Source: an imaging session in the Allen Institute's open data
# The picture with the weakest flash response keeps interneurons most active in a column of mouse visual cortex

A mouse watched eight photographs flash on a screen for an hour. Seven of them drove the inhibitory neurons in one column of its primary visual cortex about as one would expect, with a pulse of activity at each flash. The eighth produced pulses less than half the usual size. Yet while that picture was being shown, the inhibitory population was more active overall than under any other. A small, mostly deep group of cells lost much of its activity, and over the next few seconds nearly half of all the cells climbed well above their usual level and stayed there. When the pictures stopped at the end of the session, the same cells did the same thing more strongly.

The second surprise was reward. Drinking the water coincided with a collapse of activity that involved nine cells out of ten. The likely main reason is that this mouse ran almost constantly and stopped to drink.

## The circuit and the experiment

Cortical inhibitory neurons, or interneurons, fall into a few families. Parvalbumin cells inhibit the bodies of excitatory neurons, and somatostatin cells inhibit their dendrites. Cells that make vasoactive intestinal peptide (VIP) mainly inhibit other interneurons. Layer 1, just below the surface, has its own interneurons, many marked by the gene Ndnf. Because these families inhibit one another, less input to the cortex can mean more activity in some of them.

In this four-month-old female, inhibitory neurons of all families were targeted with the calcium indicator jGCaMP8s. A microscope imaged eight planes in one column of primary visual cortex, 400 µm wide and 26 to 298 µm deep, 9.5 times a second. This account rests on 466 cells, leaving aside possible duplicates between planes and cells spoiled by drift or the image edge. Activity is given as percentage fluorescence above each cell's baseline (ΔF/F), an indirect measure of firing in which zero need not mean silence. The families cannot be told apart in this recording, so any family name given to these cells is a guess.

The mouse was at the training stage in which natural pictures are first used, though it may have seen them on earlier days. One picture flashed for 250 ms every 750 ms, with grey in between, for a stretch that typically lasted about 10 s. Then another took its place, and a prompt lick earned water. There were 231 such changes. The mouse ran for 83% of the hour and covered about 1.3 km. Repeated flashes excited 364 cells and suppressed 16, and the population response began within about 60 ms.

## One picture shifts the whole population

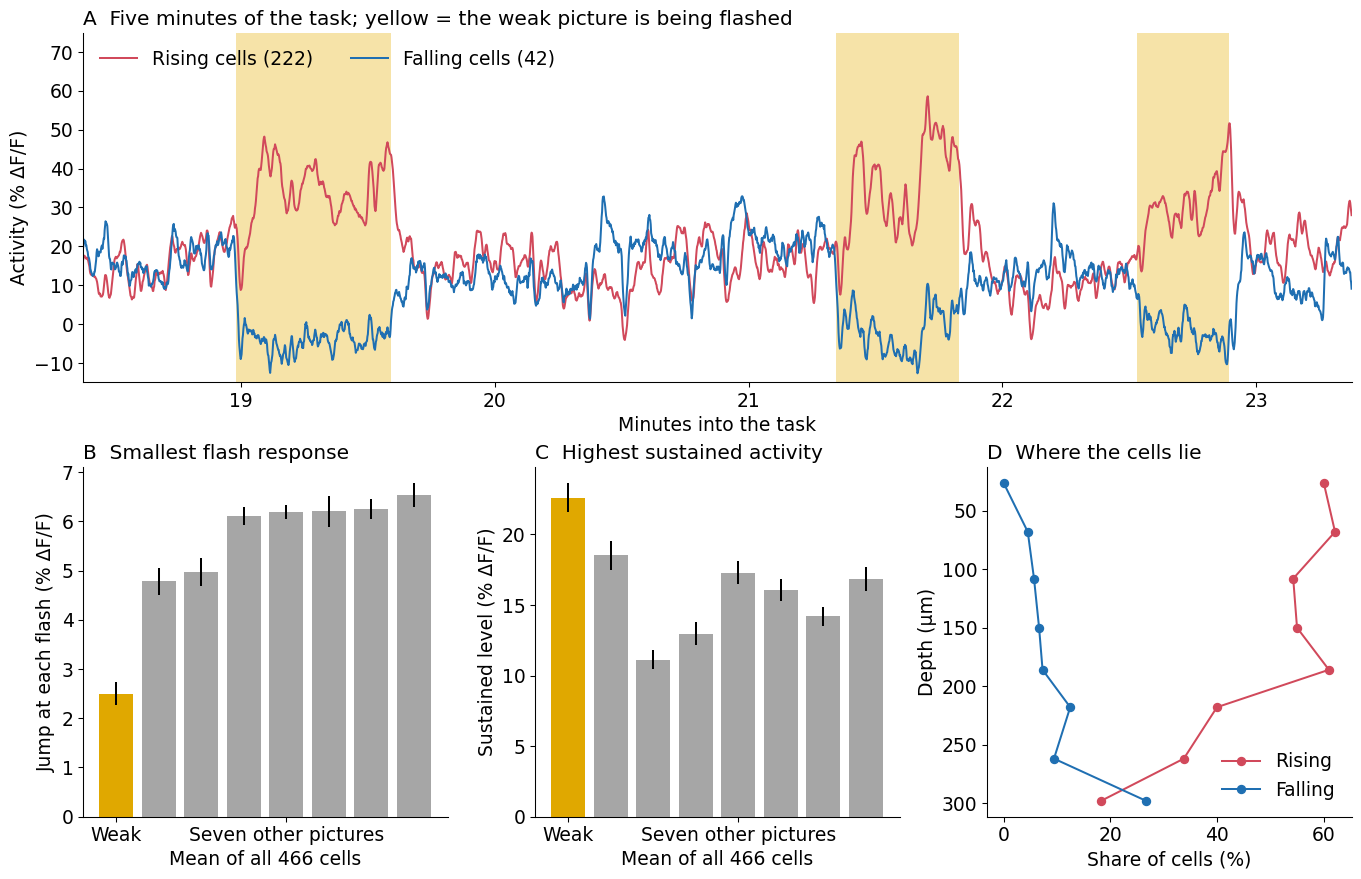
Call the odd photograph the weak picture. Averaged over all cells, each of its flashes raised activity by 2.5 percentage points, against 4.8 to 6.5 for the other seven (panel B). Its flash response was below the average of the others in 88% of cells. But the sustained level, the mean over flash and grey together from the fifth presentation onward, was 23% under the weak picture and 11 to 19% under the rest (panel C).

Two groups of cells, the two ends of a continuum, moved in opposite directions (panel A). In 222 "rising" cells, 48% of the population, the sustained level went from 15% to 32%. In 42 "falling" cells, 9% of the population, it dropped from 23% to 2%. Other pictures also shifted many cells, but none raised even half as many. Falling cells dropped in all 29 stretches of the weak picture, and rising cells climbed clearly in all but the first. The shift did not fade in stretches longer than 15 s. Of 192 cells identified from the first half of the session alone, 189 moved the same way in the second half.

Running and licking do not explain it. Running speed was 43 cm/s under both the weak picture and the others, and the shift remained when the mouse was not licking and when it stood still. Nor is it glow from the surrounding mesh of axons and dendrites. Rising cells brightened about three times as much as their surroundings, and falling cells dimmed while their surroundings brightened.

The pictures used in this task are matched for mean brightness and overall contrast (Garrett et al., 2020, eLife). A plausible guess is that the weak picture happens to be featureless in the patch of the visual field served by this column. The pictures and the cells' receptive fields were not available to check this.

## The fall is fast and the rise is slow

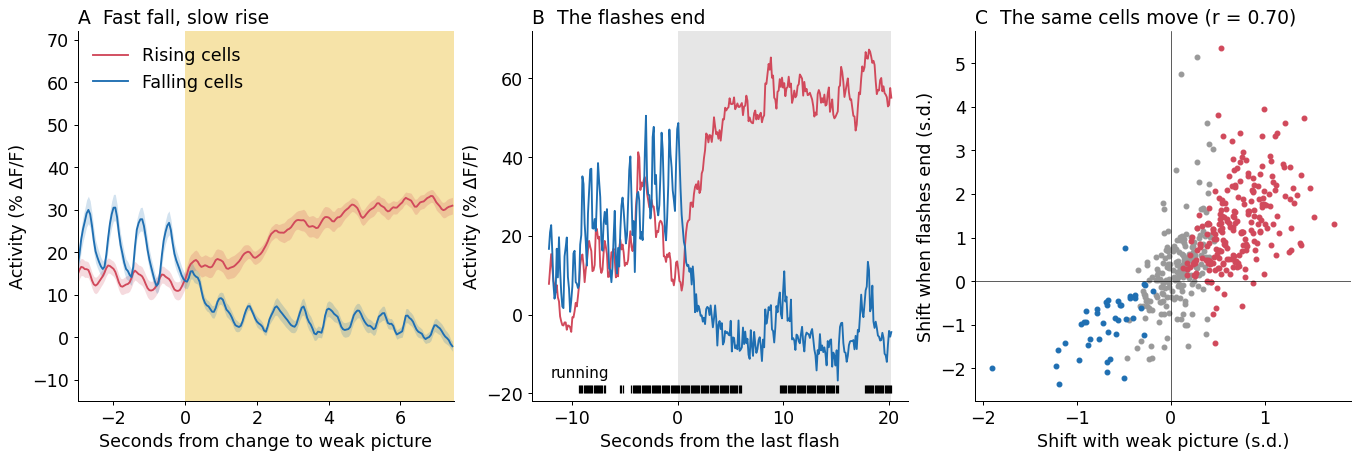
The two groups differ in more than sign. Falling cells were strongly visual: an ordinary flash raised them by 15 points, compared with 3 points for rising cells. They also lay deeper, at a median of 262 µm, whereas about half of the rising cells lay within 108 µm of the surface. Rising cells made up 54 to 62% of every plane down to 186 µm but only 18% of the deepest. Falling cells were absent from the top plane and made up 27% of the deepest (panel D of the first figure).

They also kept different time (panel A above). On 18 changes to the weak picture that the mouse let pass, falling cells were halfway down after 0.45 s. Rising cells took 2.3 s to get halfway up (95% interval 1.9 to 2.9 s). When the weak picture gave way to another, falling cells recovered at the first flash and rising cells needed about 1.7 s to come halfway down. A sluggish indicator is unlikely to be the whole reason, because the same rising cells completed most of their response to the start of running in about 0.7 s.

Other work suggests a mechanism. In visual cortex, somatostatin cells prefer high contrast, VIP cells prefer low contrast, and the two inhibit each other (Millman et al., 2020, eLife). In auditory cortex, somatostatin cells suppress layer 1 Ndnf cells more as sounds get louder, and blocking their output removes this suppression (Abs et al., 2018, Neuron). The falling cells may therefore be somatostatin cells that lose their drive, releasing VIP and layer 1 cells, although their depth and strong flash responses would also suit parvalbumin cells. The two-second lag would then call for an extra slow step, such as the decay of long-lasting inhibition or recovery from adaptation.

The recording does not support a simple seesaw, however. Across the seven ordinary pictures, the levels of the two groups were unrelated (correlation −0.01). From one stretch of a given picture to the next they were only weakly opposed (−0.19). Running lifted both together. If release from inhibition is the cause, it may require the falling cells to lose most of their drive.

## The end of the flashes has the same effect, only stronger

Imaging continued for 20 s after the last flash, with the screen presumably grey. Falling cells dropped from 27%, their level over the preceding minutes, to −4%. Rising cells climbed from about 20% to 55% and stayed there through two pauses in running (panel B). No equally long period in the preceding hour had held them above 41% on average. Of the 222 rising cells, 212 went up, and of the 42 falling cells, 41 went down.

Cell by cell, the shift at the end of the flashes matched the shift under the weak picture, with a correlation of 0.70 (panel C). No other picture gave more than 0.09, and none of 111 comparison periods without the weak picture gave more than 0.38. This column seems to treat the weak picture as something close to a blank screen.

A possible trace of the same rise appeared between ordinary flashes. In 105 cells, activity ramped upward during the last 300 ms of grey; 68 of these were rising cells and only 3 were falling cells. VIP cells are known to ramp between familiar pictures and when an expected flash is omitted (Garrett et al., 2020). Such ramps can be read as anticipation. Here they were twice as large late in the session, when the mouse had largely stopped working for water. They probably do not reflect anticipation of reward, though they also grew with running speed, which doubled over the same period.

One observation resists the blank-screen account. In the seconds before the first flash of the session, falling cells were quiet, but rising cells were not elevated: they sat at 10%, against 11% once flashes began. The first stretch of the weak picture, half a minute into the task, also lowered the falling cells while raising the rising cells by only 1.5 points. Losing visual drive is apparently not enough. The rise may be a rebound that needs minutes of prior stimulation, or it may need a state that the mouse had not yet reached. The start and the end each happened only once, and arousal was not measured, so neither idea can be tested here.

## Reward coincides with a collapse, probably because the mouse stops

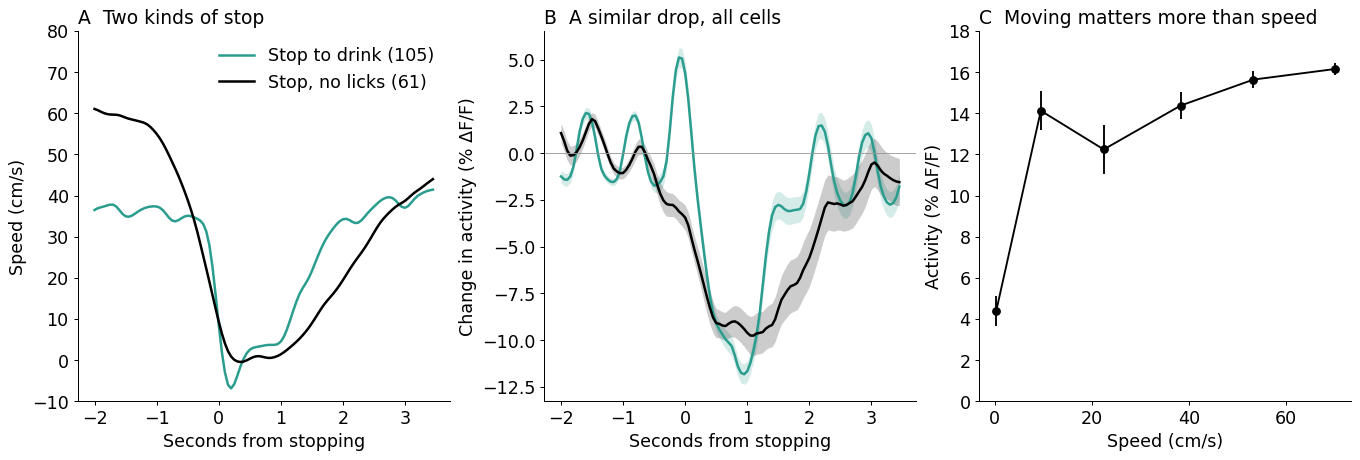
To collect water the mouse braked abruptly, stood for about 1.2 s and ran on. Mean activity fell on nearly every one of 105 such stops, by 10 points on average from a level of 16%. Of the 466 cells, 426 decreased reliably and 3 increased, about the number expected by chance. The brief peak just before the stop in panel B is the response to the changed picture.

This could be mistaken for a reward signal. But on 61 occasions, mostly late in the session, the mouse stopped with no water and no licking. Activity then fell by 9 points, and largely in the same cells (correlation 0.68). These pauses tended to last longer, and those as brief as a stop to drink gave a drop of 6 to 7 points. Stops with unrewarded licking gave 6 points. Stopping is thus enough to produce about two-thirds of the collapse, and reward may contribute to the rest.

What mattered most was whether the mouse moved at all (panel C). In the later part of the session, activity was 4% at rest and 16% above 60 cm/s. It was already 14% at 3 to 15 cm/s, speeds that the mouse passed through briefly as it started or stopped. Standing still also halved the flash response, from 5.1 to 2.5 points. Movement of the brain under the microscope could contribute, since the surrounding mesh dimmed at stops almost as much as the cell bodies, 7% against 9%. But about three-quarters of the cells still fell with that glow fully subtracted, and so slight a dimming could not halve a visual response.

Running is known to excite VIP, somatostatin and parvalbumin cells alike during visual stimulation (Pakan et al., 2016, eLife), probably through neuromodulators and added excitatory drive. Withdrawal of that drive is the likely cause of the collapse. What is missing is the widespread activation of VIP cells that follows reward early in the learning of an auditory task, a response that tends to be slow in visual cortex (Szadai et al., 2022, eLife). Only 13 cells here showed a clear delayed rise, two to three seconds after a rewarded change. In a mouse that stops to drink, any such response may be hidden by the loss of running.

## Changes still register after the mouse quits

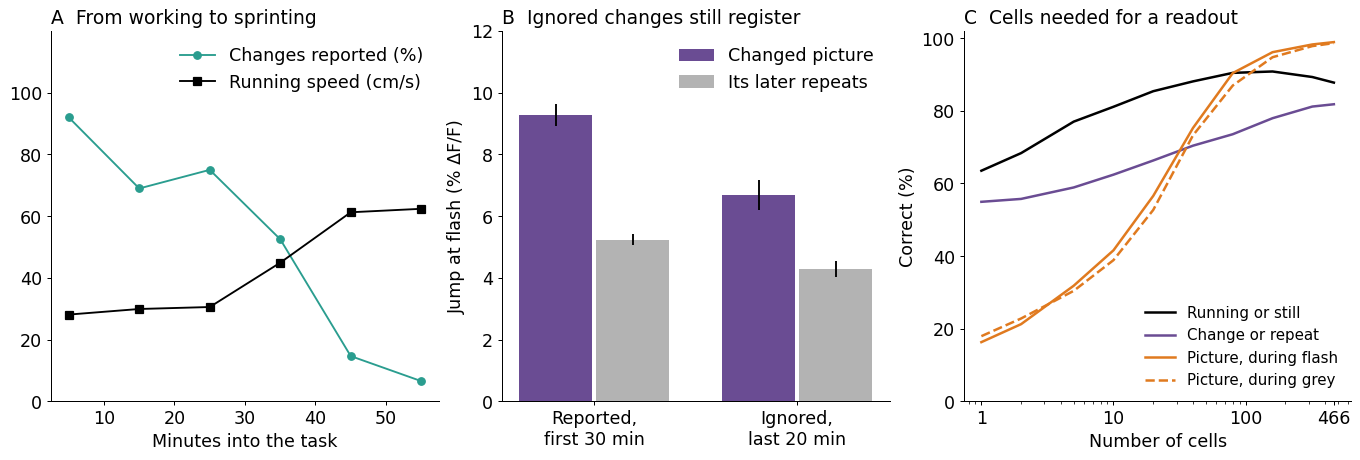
In the first half hour the mouse ran at about 29 cm/s and reported 73 of 94 changes (78%), while licking to 21% of comparable repeats. In the last 20 minutes it reported 9 of 87 (10%) and ran at about 62 cm/s (panel A). It gave up the task by sprinting, so its late misses are unlikely to reflect drowsiness.

A changed picture evoked a response 1.6 times that to later repeats of the same picture, 7.7 against 4.7 points. This enhancement was reliable in roughly a third of the cells, spread over all depths. On missed changes, where no drinking intervened, it was gone by the second flash. Rapid, picture-specific adaptation of the excitatory input is the simplest explanation.

The enhancement outlasted the mouse's interest (panel B). It was 1.8-fold for changes reported in the first half hour and 1.6-fold for changes ignored in the last 20 minutes. The absolute excess did shrink, from 4.0 to 2.4 points, but engagement, speed and elapsed time all changed together, so the cause is unknown. The population still distinguished a change from a repeat on 76% of late ignored trials, compared with 86% of reported ones.

Response size was a poor guide to which pictures the mouse would report. In the first 40 minutes it caught 16 of 16 changes to one picture, 9 of 17 to the weak picture, and only 5 of 16 to the picture that evoked the largest change response. The pattern of activity in the first 200 ms did predict a lick modestly, with 67% accuracy against 55% for picture-matched shuffles. Early movement could account for that, and simply knowing which picture had appeared did better, at 77%. The late failures probably arise mainly beyond this circuit.

## Each picture leaves a standing pattern

Interneurons are often described as broadly tuned, and the typical cell here was excited by seven of the eight pictures. Even so, the sustained level depended on the picture in 97% of cells, and in 91% with the weak picture left out. On held-out stretches of the session, a linear readout identified which of the eight pictures was repeating from a single flash (panel C). It was right 42% of the time with 10 randomly chosen cells, 75% with 40, 90% with 80 and 99% with all of them; chance is 12.5%. Forty cells from the top plane alone reached 70%.

Running was cheaper to read than the picture: 10 cells told running from rest with 81% accuracy. Change was the most expensive, reaching only 82% with every cell. Chance is 50% for both.

The picture could be read just as well from the last part of the grey interval, also at 99%. The pattern was stable, since a readout built on the first half hour scored 98% in the last 20 minutes, and it survived standing still. It also lagged the screen. On the first flash after a change, the cells' levels still indicated the old picture 73% of the time, while the jumps riding on those levels indicated the new one 88% of the time.

It is tempting to call this a memory of the previous picture, which is just what the task requires. But calcium lingers after firing ends, and that alone could bridge half a second. The safer conclusion is that each picture sets its own pattern across the interneurons, probably because each cell pools a different sample of nearby excitatory neurons.

## A few unusual cells

Three cells in the top plane, within layer 1, averaged only 7 to 9% through the whole task, with occasional bursts, and then held 108 to 203% after the flashes ended. The weak picture moved them far less. They might be layer 1 cells that even a little somatostatin input can hold down. But they averaged under 20% before the first flash, so they do not simply signal an empty screen.

Three other cells, 186 to 262 µm deep, reversed the usual preference for change. Their response to a new picture was only 37 to 66% of their response to its later repeats. All three were falling cells. Excitatory synapses onto somatostatin cells typically strengthen with repeated use, which could produce this, though that is a guess.

Finally, only 3 to 5% of cells became reliably more active in the 300 ms after a picture vanished than they had been as it ended, most by just a point or two. Nearly all lay at 150 µm or deeper, and one answered both onset and offset with separate peaks. In this one column of one mouse, prompt responses to a picture's disappearance were rare, though fading calcium from the flash could hide small ones. The main response to missing visual input was the slow rise shared by nearly half of the interneurons.

